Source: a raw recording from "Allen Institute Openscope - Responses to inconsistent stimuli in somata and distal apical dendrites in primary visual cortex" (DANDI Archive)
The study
Mice were habituated to repeating visual sequences with consistent features. Inconsistent events were then introduced during two-photon calcium imaging of visual cortex pyramidal neurons, in one of four planes: cell bodies or distal apical dendrites of layer 2/3 or layer 5.

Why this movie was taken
One of 50 sessions, not chosen for its content; session 2 of 4 for male mouse 433448 (Rbp4-Cre_KL100;Camk2a-tTA;Ai93, 107 days), awake, head-fixed on a running disc. The plane is layer 5 distal apical dendrites, 20 µm deep. GCaMP6f brightens as calcium rises. Left: fluorescence, fixed contrast. Right: same field, dF/F against each pixel's clip median, black 0% to white +63%; decreases are not shown. 160 frames, about 0.3 s apart, 0 to 47.58 s; each averages 9 raw frames, so faster changes blur. 1.04 µm pixels; motion-corrected by the authors, smoothed. Images A, B, C, D then grey, 0.3 s each, repeat every 1.5 s (first A at 0.1 s); mean orientation varies between repeats. An inconsistent image (other patch positions, orientation turned 90 degrees) replaces D at 17.5, 19.0, 20.6 and 22.0 s. The mouse runs throughout (2 s means 14-23 cm/s); pupil 0.60-0.65 mm.

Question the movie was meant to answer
Does dendritic calcium activity change with the image sequence or the inconsistent images, and if so where and when?

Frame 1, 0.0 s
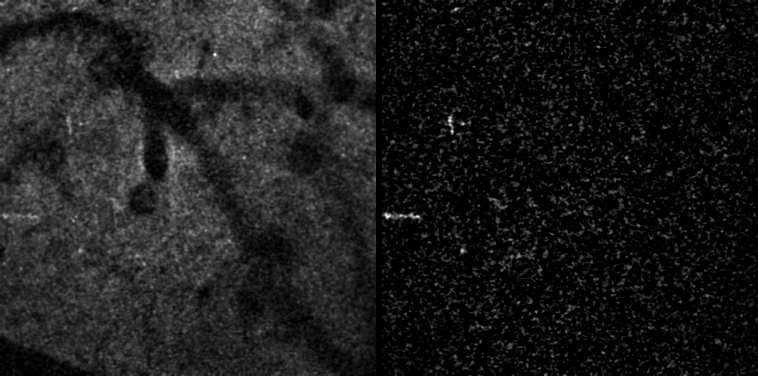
This is the outermost layer of visual cortex, where layer 5 pyramidal neurons, whose cell bodies lie hundreds of micrometres deeper, spread their apical tufts. GCaMP6f in these cells makes the fine dendrites a dense, dim felt, crossed by dark branching blood vessels that hold no indicator and shadow the tissue beneath. From other work, tufts receive feedback from higher areas along with thalamic and neuromodulatory input, while the basal dendrites take much of the feedforward drive. Tuft calcium can rise through local NMDA spikes, broader dendritic calcium spikes or back-propagating action potentials, so a bright branch alone does not reveal which. The experiment asks whether the learned A-B-C-D sequence, and later the mismatched D, changes this activity, as expected if feedback carries predictions.

At this moment most of the tuft is near its baseline, with only noise in dF/F. A thin, straight dendritic segment at the field's edge and a short branch, with a fainter spot beside it, are already elevated in calcium. Because the first A in the clip starts only at 0.1 s and GCaMP6f decays over hundreds of milliseconds, these transients probably began earlier, perhaps with running or preceding input, and cannot be credited to A.

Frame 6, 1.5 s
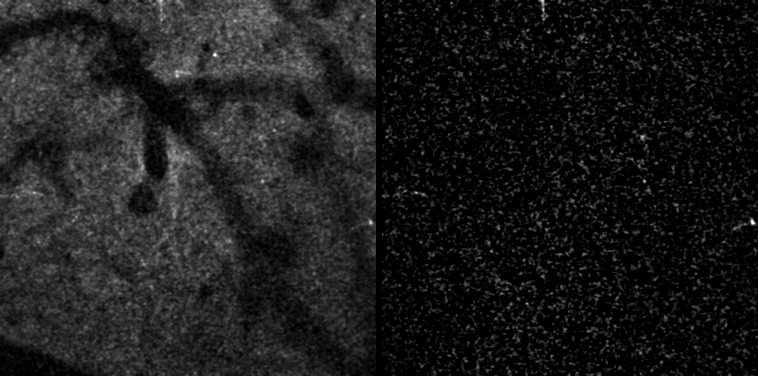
Calcium activity in individual tuft dendrites is sparse and short-lived through this first A-B-C-D pass, moving from one set of segments to another. The two segments bright at the start fall to about a quarter of their signal within 0.3 s, leaving a faint trace. That is a half-time of about 0.15 s, quick but within reach of GCaMP6f, so they were probably already decaying when the clip began.

Around 0.9 s, near the end of C, several scattered spots and short pieces of dendrite brighten together. The surrounding felt also brightens evenly, to about 6% above its level in grey and A, so many unresolved processes probably gain a little calcium at once. Most of this fades by 1.2 s. During the grey period at 1.5 s, different processes at the field's edges are elevated, one of them a punctum already faintly visible at 1.2 s. Such isolated segments fit local dendritic events or a few active neurons whose tufts only partly cross this plane. One pass cannot tie either signal to an image.

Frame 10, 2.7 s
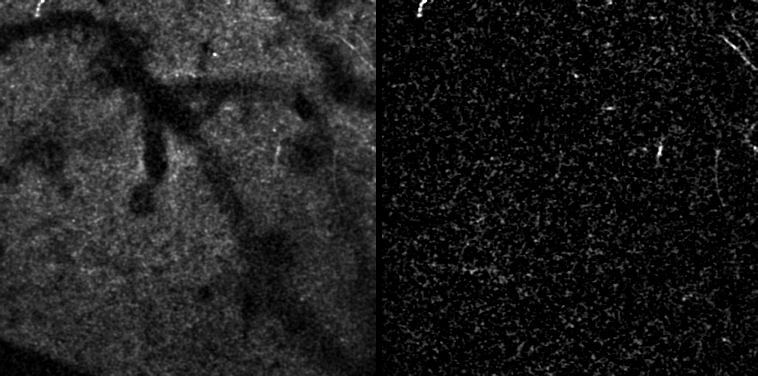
Many tuft dendrites raise their calcium together at about 2.4 s, during image C, after a quiet spell in A and B when the edge segments active at 1.5 s decay. The group includes a long branch running across the lower left, another near the lower corner, several short pieces and a pair of parallel dendrites near the upper-right vessel. They lie far apart, so either several neurons received shared drive or widely spread branches of a few tufts were active together.

By 2.7 s, during D, they have diverged. The lower-left branches keep only about a third of their signal, while the parallel pair, a short central segment, a long thin process and a beaded branch at the upper edge are brighter. Those rises probably reflect later or sustained calcium entry.

Beneath these branches, the felt has risen by about 6% from grey and A to C in both passes. That repeat suggests a sequence-driven input spread over many processes, with a few dendrites responding strongly on top of it, although two cycles are too few to separate it from chance.

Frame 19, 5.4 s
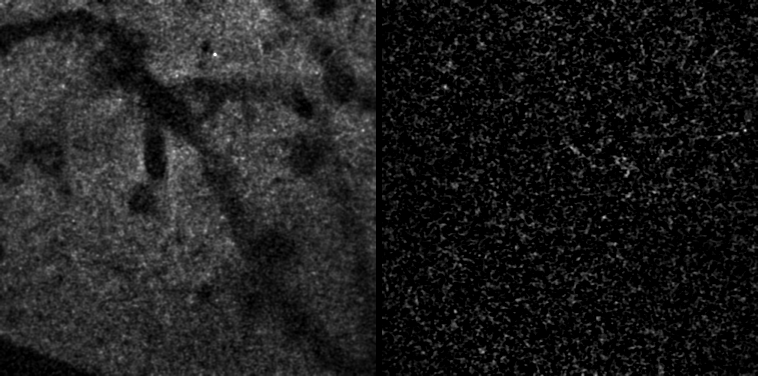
The tuft falls almost silent after the 2.7 s burst. By 3.0 s, in the grey period, the parallel pair, the central segment and the long thin process have lost about three quarters of their signal and are barely visible, while the beaded branch at the upper edge still keeps half. A half-time of about 0.15-0.3 s fits ordinary GCaMP6f decay once calcium entry ends; the beaded branch, which also peaked at 2.7 s, clears more slowly.

The next pass recruits few dendrites. A short segment flickers at 3.6 s (B), then a different, long branch on the left and a small spot low in the centre brighten at 4.2 s (D) and are nearly gone by 4.5 s. At 5.4 s, in the fourth C, a thin process near the right edge and a loose central cluster rise only weakly.

The felt again peaks in C in both passes, at about half its earlier size. The strong 2.7 s branches do not return, so a repeating diffuse signal does not mean that each image reliably drives the same dendrites.

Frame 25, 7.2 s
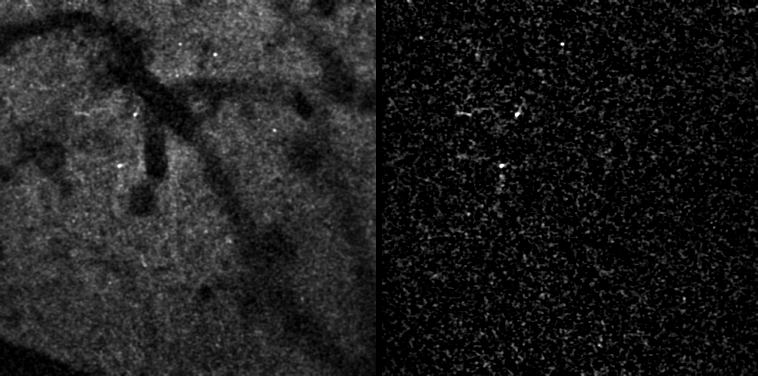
The tuft stays nearly silent through the fourth D, the grey period and the next A, then a small cluster becomes active. The weak processes seen at 5.4 s are gone by 5.7 s. A single punctum brightens at 6.6 s (B) and stays lit. At 6.9 s (C) two more appear beside the short vertical vessel, and by 7.2 s (D) both are brighter, joined by a short branch to their left and a faint beaded trail below the lower one.

The stepwise build-up over about 0.6 s fits repeated or sustained calcium entry. The puncta may be dendrites crossing the plane steeply, and their close grouping suggests neighbouring parts of one tuft. The vessel outlines hold steady, so a change of depth is not needed to explain the rise.

The felt again crests in C at 6.9 s, just as this cluster begins. The cluster itself is yet another set of segments, so reliable drive of particular dendrites by one image remains unsupported.

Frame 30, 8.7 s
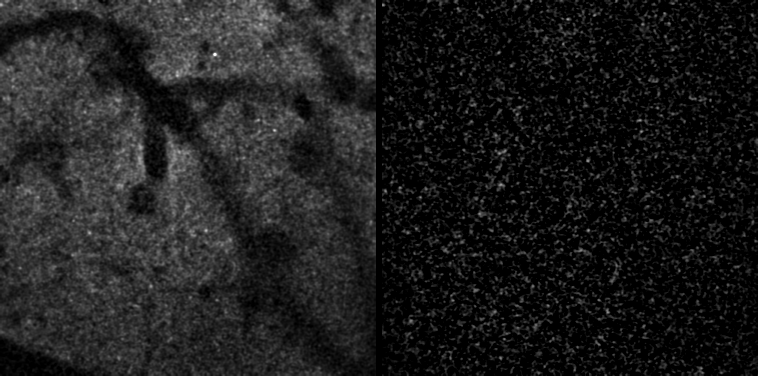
The active cluster beside the vertical vessel lets its calcium fall back, and the resolved dendrites end the sixth pass quiet. By 7.5 s (grey) the short left branch and beaded trail have almost gone, while the two puncta stay bright. Both dim by 7.8 s (A), with the upper one still faint at 8.1 s (B). This graded decline over 0.6-0.9 s fits indicator decay with some continued calcium entry. The punctum lit since 6.6 s lasts until 7.8 s.

Other segments act briefly on their own: a thin process along the upper edge at 7.8 s, and a small low central group from 7.5 to 8.1 s that is nearly gone at 8.4 s.

During C and D (8.4 and 8.7 s) no dendrite is clearly active, yet the felt at 8.4 s rises about 8% above its grey and A level, one of its largest crests so far. It has now peaked in C in all six passes. The diffuse signal therefore follows the sequence while bright branches come and go independently, as expected if many thin processes share weak visually driven input and few reach a spike.

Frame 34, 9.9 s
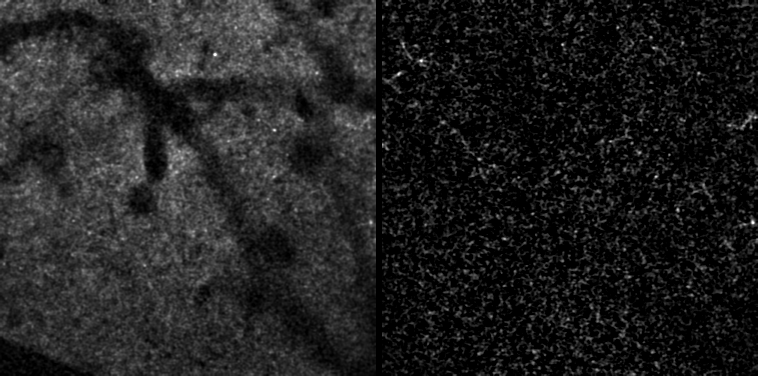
The tuft moves from near silence to a loose, scattered recruitment during the seventh pass. One punctum at the right edge, faint in the grey period (9.0 s), becomes bright during A (9.3 s), stays bright in B with a faint stub of process beside it, and dims by 9.9 s. It is the same site that was active in grey at 1.5 s, so this dendrite is recruited twice, without a fixed image: its rise began before A, and A probably did not trigger it. Its persistence fits sustained calcium entry into a local segment or a dendrite crossing the plane steeply. Two small central spots brighten weakly in B and are lost by 9.9 s.

In C (9.9 s), short branches at the upper left, a thin beaded process running down from them and a Y-shaped branch at the right edge become active together. They ride on the felt's seventh successive crest in C. Shared visual or feedback drive could lift both, but 8.4 s brought the crest without any branch, so the drive only sometimes takes dendrites across threshold.

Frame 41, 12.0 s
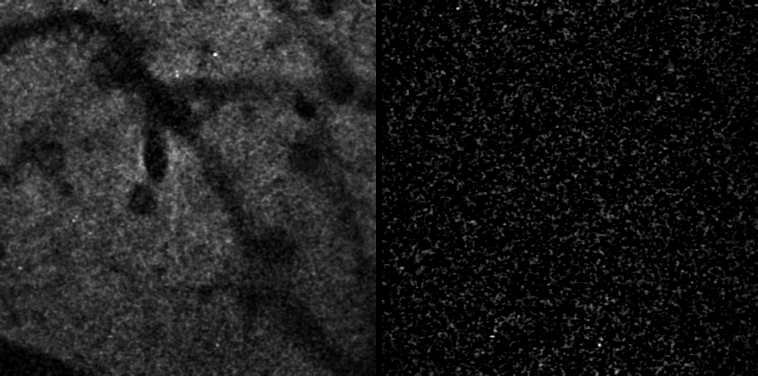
One long tuft dendrite now gives the clearest single-branch event in several passes, while the rest of the layer stays quiet. The 9.9 s group has mostly gone by 10.2 s (D), when a thin, straight process near the upper edge brightens, while the right-edge Y keeps part of its signal. The new process fades through the grey period and is lost by 10.8 s (A), a decline compatible with indicator decay.

By 11.4 s (C) a long dendrite entering from the left edge is strongly elevated, with a weaker branch below it. The long one stays bright along its length at 11.7 s (D), at about 70% of its peak, as the lower one fades, so calcium probably spread through a whole branch. A dendritic spike or back-propagating action potentials could do this.

Only a trace of it, about 15%, remains at 12.0 s (grey). A fall to that level over 0.6 s needs nothing beyond GCaMP6f clearance after entry stops. It runs above the lower-left branch of 2.4 s, not along it, so a different dendrite is active this time.

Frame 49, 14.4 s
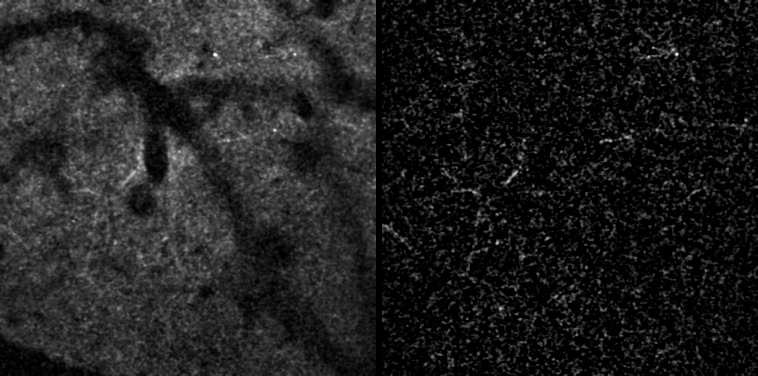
The tuft moves from near silence, through one brief branch event, to the broadest recruitment since 9.9 s. In the ninth pass nothing is clearly active in A or C (12.3 and 12.9 s). In D (13.2 s) a thin, curved dendrite between the vertical vessel and the field's right side brightens along much of its length, and by grey (13.5 s) it is lost. A small low spot lasts slightly longer.

B of the next pass (14.1 s) is quiet, then by 14.4 s (C) separate segments rise together: a short, strong one beside the vertical vessel, a branch and beaded trail to its left, a left-edge process and one near the upper right. The far end of the 13.2 s dendrite also brightens again, and one of its segments had been lit at 2.4 s, also in C, so this branch is repeatedly engaged late in the sequence.

The felt crests in C in both passes, weakly at 12.9 s and more strongly at 14.4 s, so recruitment of branches here goes with the larger crest. Shared visual, feedback or arousal input is plausible.

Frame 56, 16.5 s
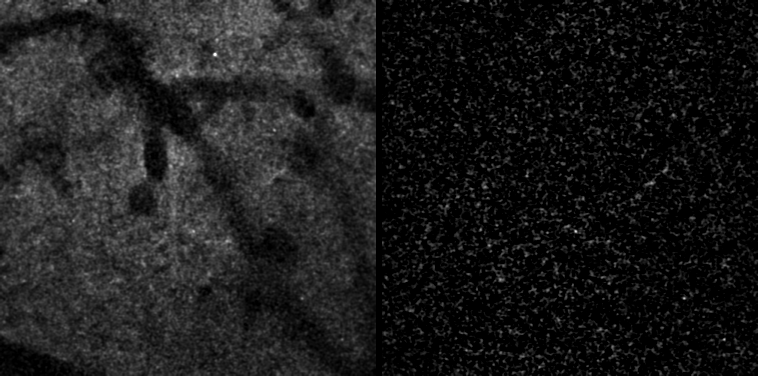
The same small group of tuft dendrites is now engaged in two successive sequence passes, the best evidence so far for recurring recruitment. In D (14.7 s) the strong segment beside the vertical vessel has dropped out, while the curved dendrite of 13.2 s lights more fully, joined by a diagonal segment in the right half, two short stubs low in the centre and the right-edge Y that was active at 9.9 s. By grey (15.0 s) almost all are lost.

B (15.6 s) engages a scattered, partly different set. Then in C and D (15.9 and 16.2 s) the same diagonal dendrite lights along a longer stretch, joined by a right-edge branch and the same two stubs. Calcium involving much of a branch fits a dendritic spike or back-propagating action potentials better than one synaptic hotspot. In grey (16.5 s) a third of the diagonal group's signal remains, an ordinary GCaMP6f decay.

Repetition late in the sequence supports C/D-biased drive, in step with the felt, which crested in C on every pass so far. All this precedes the first inconsistent image, so such recruitment needs no violation.

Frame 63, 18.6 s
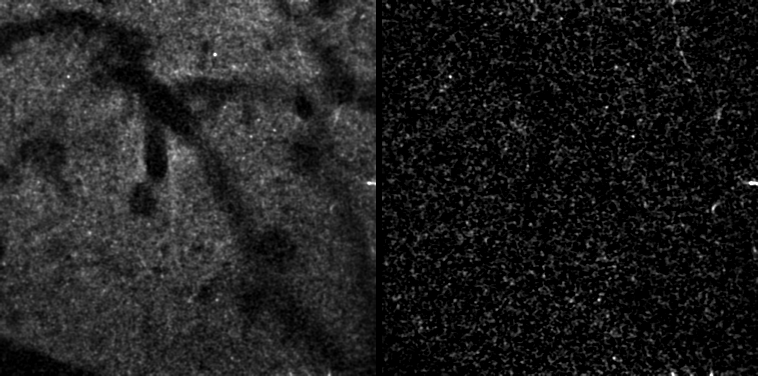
The resolved dendrites stay nearly silent through the rest of the sequence before the first inconsistent image, then several become active together shortly after it. The diagonal dendrite is lost by 16.8 s, and A, B and C (16.8-17.4 s) engage nothing clear, although the felt makes its usual crest in C. At 18.0 s, in the grey just after the mismatched image, only a small punctum and a faint trace at the right edge are visible. The felt, however, which sat below its running baseline in all twelve earlier grey periods, is now slightly above it, and it climbs to about 2-3% above through A and B.

By 18.3 s (A) a thin, hooked dendrite at the upper edge, a short segment below it, a punctum and a very bright right-edge process are elevated. At 18.6 s (B) the hooked branch dims by about half, but the edge process remains at its peak and the punctum shows as a curved stub, which fits continuing calcium entry.

A delayed mismatch response is possible, stronger as a diffuse rise than in any one branch, but one trial cannot separate it from a slow spontaneous swell, and comparable bursts preceded any violation.

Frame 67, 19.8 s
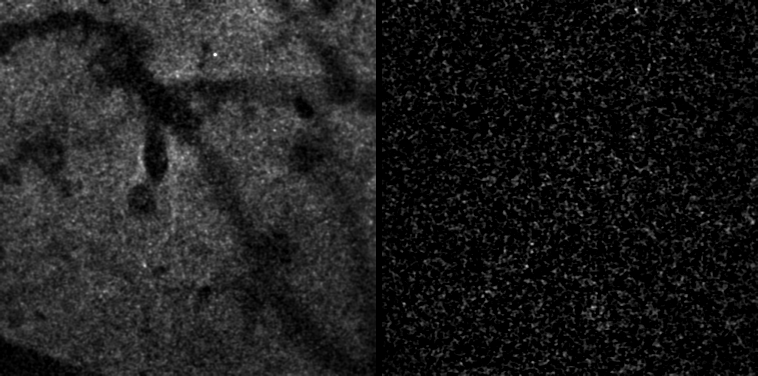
Many dendrites in the lower left raise their calcium together, in the strongest and most tree-like event so far. At 18.9 s, late in C, forked, beaded segments appear there, with a fainter branch reaching toward the centre. By 19.2 s the fork on the left and the central branch are bright over longer stretches. The Y-shaped branch points and clustered, fanning layout suggest much of one tuft, or a few overlapping tufts, rather than isolated synaptic hotspots. A tuft-wide calcium spike or a burst of back-propagating action potentials probably caused it. The right-edge process fades meanwhile, to about 40% at 18.9 s.

The mismatched image comes on at about 19.0 s. Since much of the group is already lit at 18.9 s, mismatch did not start the event, though it could have prolonged it.

By 19.5 s (grey) the group has lost over 80% of its signal, at the fast end of GCaMP6f decay, and A (19.8 s) evokes nothing clear. The felt does the opposite: at 19.5 s it stands about 5% above its running baseline, at a phase when it is normally lowest, then falls by 19.8 s. That second raised grey after a mismatch suggests a diffuse response to the inconsistent image, although spread from the burst's unresolved branches could contribute.

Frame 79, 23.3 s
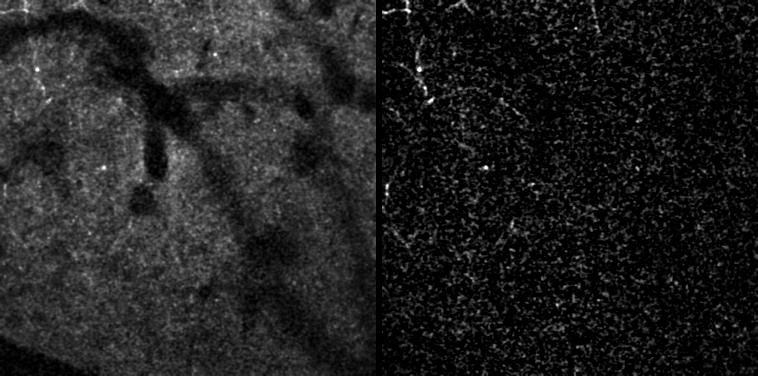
The third inconsistent image is followed by a branched dendritic event, and the fourth by near silence. Before the third, two puncta beside the vertical vessel and a process at the upper edge are visible at 20.3 s (C). At 20.9 s, as that image gives way to grey, the puncta are brighter, a curved dendrite on the right lights, and a strong right-edge process appears. By 21.2 s (A) the curved piece has become a compact, branched, beaded arbor at its peak, with further short branches along the top. Arbor and edge process remain at 21.5 s (B) and are lost by 21.8 s. Calcium on several sides of the branch points fits a spike invading one local arbor.

The felt loses its usual crest in C in these two passes. It is raised in the grey after the third mismatch (about 2% above baseline) but low after the fourth (about 2.5% below), so three of four mismatches were followed by an unusually bright grey period. Only scattered spots remain at 22.1 s and nothing clear at 22.7 s (A). At 23.3 s (C), a beaded upper-left dendrite and several edge branches rise together, with the felt's crest restored. They do not overlie the 9.9 s group, so this is a new recruitment.

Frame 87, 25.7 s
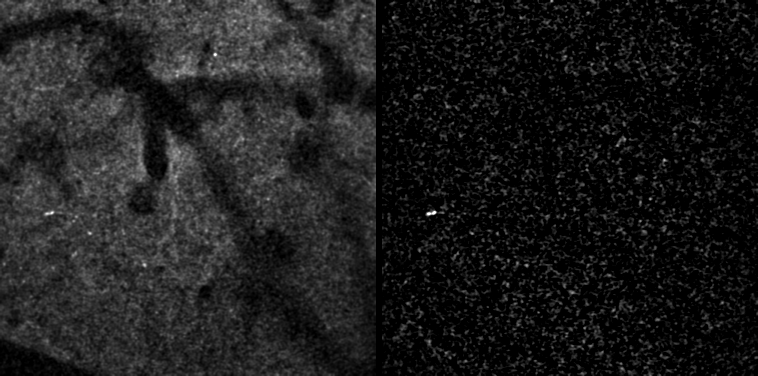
The burst that began during C spreads into a forked arbor by 23.6 s, soon after the expected D has returned. The beaded upper-left dendrite is now lit along converging branches, with a side branch reaching toward the centre, while the edge branches and a few short central stubs also strengthen. Calcium on both sides of branch points fits a dendritic spike or back-propagating action potentials invading much of one tuft, though several tufts could overlap. Because it grows during an ordinary D, it needs no mismatch.

At 23.9 s (grey) the arbor has fallen to about a fifth of its peak, but the upper-edge process is still at its maximum and keeps over half at 24.2 s (A), so it follows its own time course and probably belongs to another branch or neuron. B, C and the next grey then engage nothing beyond isolated puncta, yet the felt makes the largest crest of the clip so far, about 7% above baseline at 24.8 s (C). A diffuse rise of this size therefore does not require a mismatch or a bright branch. At 25.7 s, about when A begins, one short segment on the left brightens sharply: a local calcium event, or a dendrite that only briefly crosses the plane.

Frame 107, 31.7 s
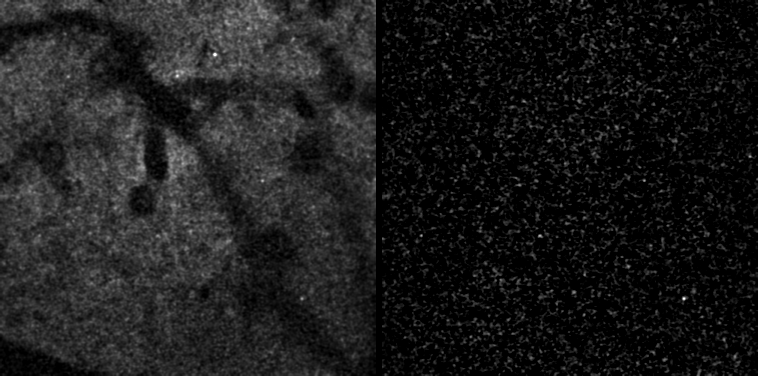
After the earlier burst, the tuft settles into six seconds of sparse activity, with a single thin dendrite as its most consistent participant. The short left segment active at 25.7 s fades over about 0.6 s and is lost by 26.6 s (D), when nothing clear replaces it. By 27.8 s (C) a beaded process descending from the upper edge is mildly elevated, with a spot farther along its course and isolated puncta at the field's edges. It is not clear at 28.7 s (A), is visible again at 29.6 s (D), and returns at 30.8 s (C) to reach its highest calcium at 31.1 s (D), together with the right-edge Y that was active at 9.9 and 14.7 s. The process keeps about half its signal at 31.4 s (grey), and both are absent at 31.7 s (A), when only a small low punctum on the right is bright.

The same branch in successive passes suggests repeated weak calcium entry, probably local input or a few back-propagating spikes in one neuron. Its C and D timing matches the felt, whose crest in C is small at first and grows again by 30.8 s. With ordinary D images restored, no lasting after-effect of the mismatches is evident.

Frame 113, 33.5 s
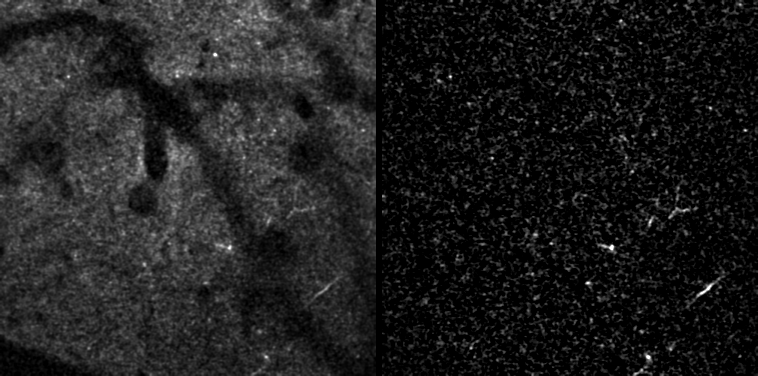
A scattered set of tuft dendrites in the lower right now produces the most coherent, best-sustained event so far, probably much of one layer 5 neuron's tuft firing together. B (32.0 s) is silent and C (32.3 s) shows a bright edge spot, a faint, different process and perhaps the first trace of the coming event. By D (32.6 s) a Y-shaped branch point, a nearby short segment, a stub, a punctum, a long diagonal dendrite and low branches are all elevated, having risen within about 0.3 s. They stay bright through grey and A (33.2 s), when calcium peaks, then fall together to about half in B (33.5 s), the Y most visibly.

The shared onset and decline fit a tuft-wide calcium spike or a burst of back-propagating action potentials; in sparsely labelled layer 5 cells of this area, sibling tuft branches are almost always active together [PMC6974354]. Co-driven neurons remain possible. These are not the dendrites of 14.7-16.2 s: the diagonal here lies lower, and only one short segment crosses a site active then. Ten seconds after the last mismatch, this event needs no violation.

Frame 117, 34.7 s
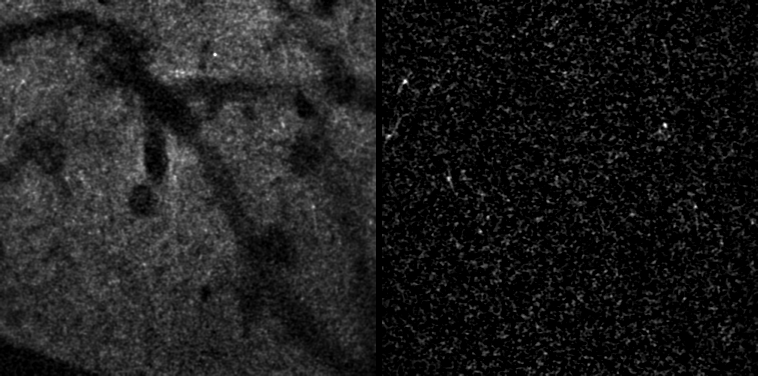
A second, separate set of tuft dendrites now becomes active in the left half of the layer, just as the lower-right event ends. The lower-right branches fall from half their peak to under a tenth by 33.8 s (C), the end of an ordinary GCaMP6f decay. A long, thin process entering from the left edge is already elevated then; it is the same dendrite that was active at 11.4 s, also in C. In D (34.1 s) it is joined by a forked upper-left branch, a curved dendrite beside it, a short left process and a Y-shaped branch low in the centre. Near-simultaneous rises across branch points fit a dendritic spike or back-propagating bursts in one or more overlapping tufts. The upper-left fork crosses the area of the 23.6 s fork but follows different branches, so it is probably another tuft sharing that patch of layer 1.

By grey (34.4 s) about a quarter of the signal remains, and in A (34.7 s) a separate upper-left process begins to brighten with a few other faint pieces. Neighbouring branches thus act at different times, which points to several tufts interleaved here.

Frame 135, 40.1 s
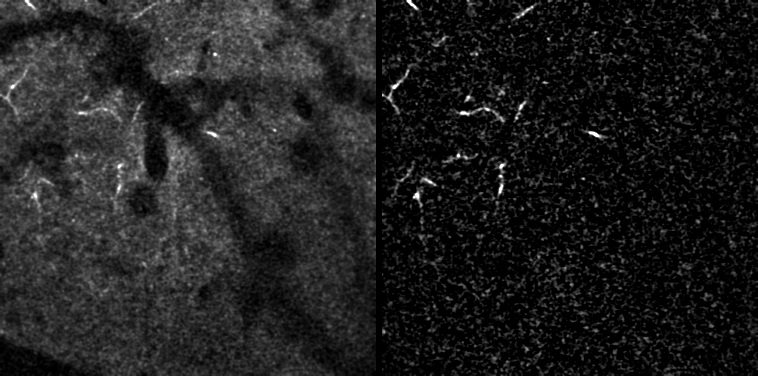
The tuft goes from its longest quiet stretch here to two widespread bursts in different dendrites within about a second. The upper-left process that began at 34.7 s first builds to a peak at 35.3 s (C) and is fading at 35.6 s (D). Nothing clear is then active at 36.5, 37.4 or 38.3 s (B, grey, C), although the felt still crests in C. At 39.2 s (A), a long process descending from the upper edge, segments farther along its apparent course, lower stubs and intense corner branches are elevated across the right half. They keep about half their signal at 39.5 s and are gone by 40.1 s (D), when the left half holds a fork, a curved dendrite, a beaded segment near the vertical vessel and several short pieces.

These groups are probably separate tufts, or sets of overlapping tufts, each invaded by a dendritic spike or back-propagating bursts. The beaded segment and neighbouring pieces are the cluster that was active alone at 7.2 s, also in D, now part of a far wider event. The right-then-left order recalls 32.6-34.1 s, but two cases may be chance. Strong recruitment in A weakens the C/D lean, and no mismatch preceded it for 17 s.

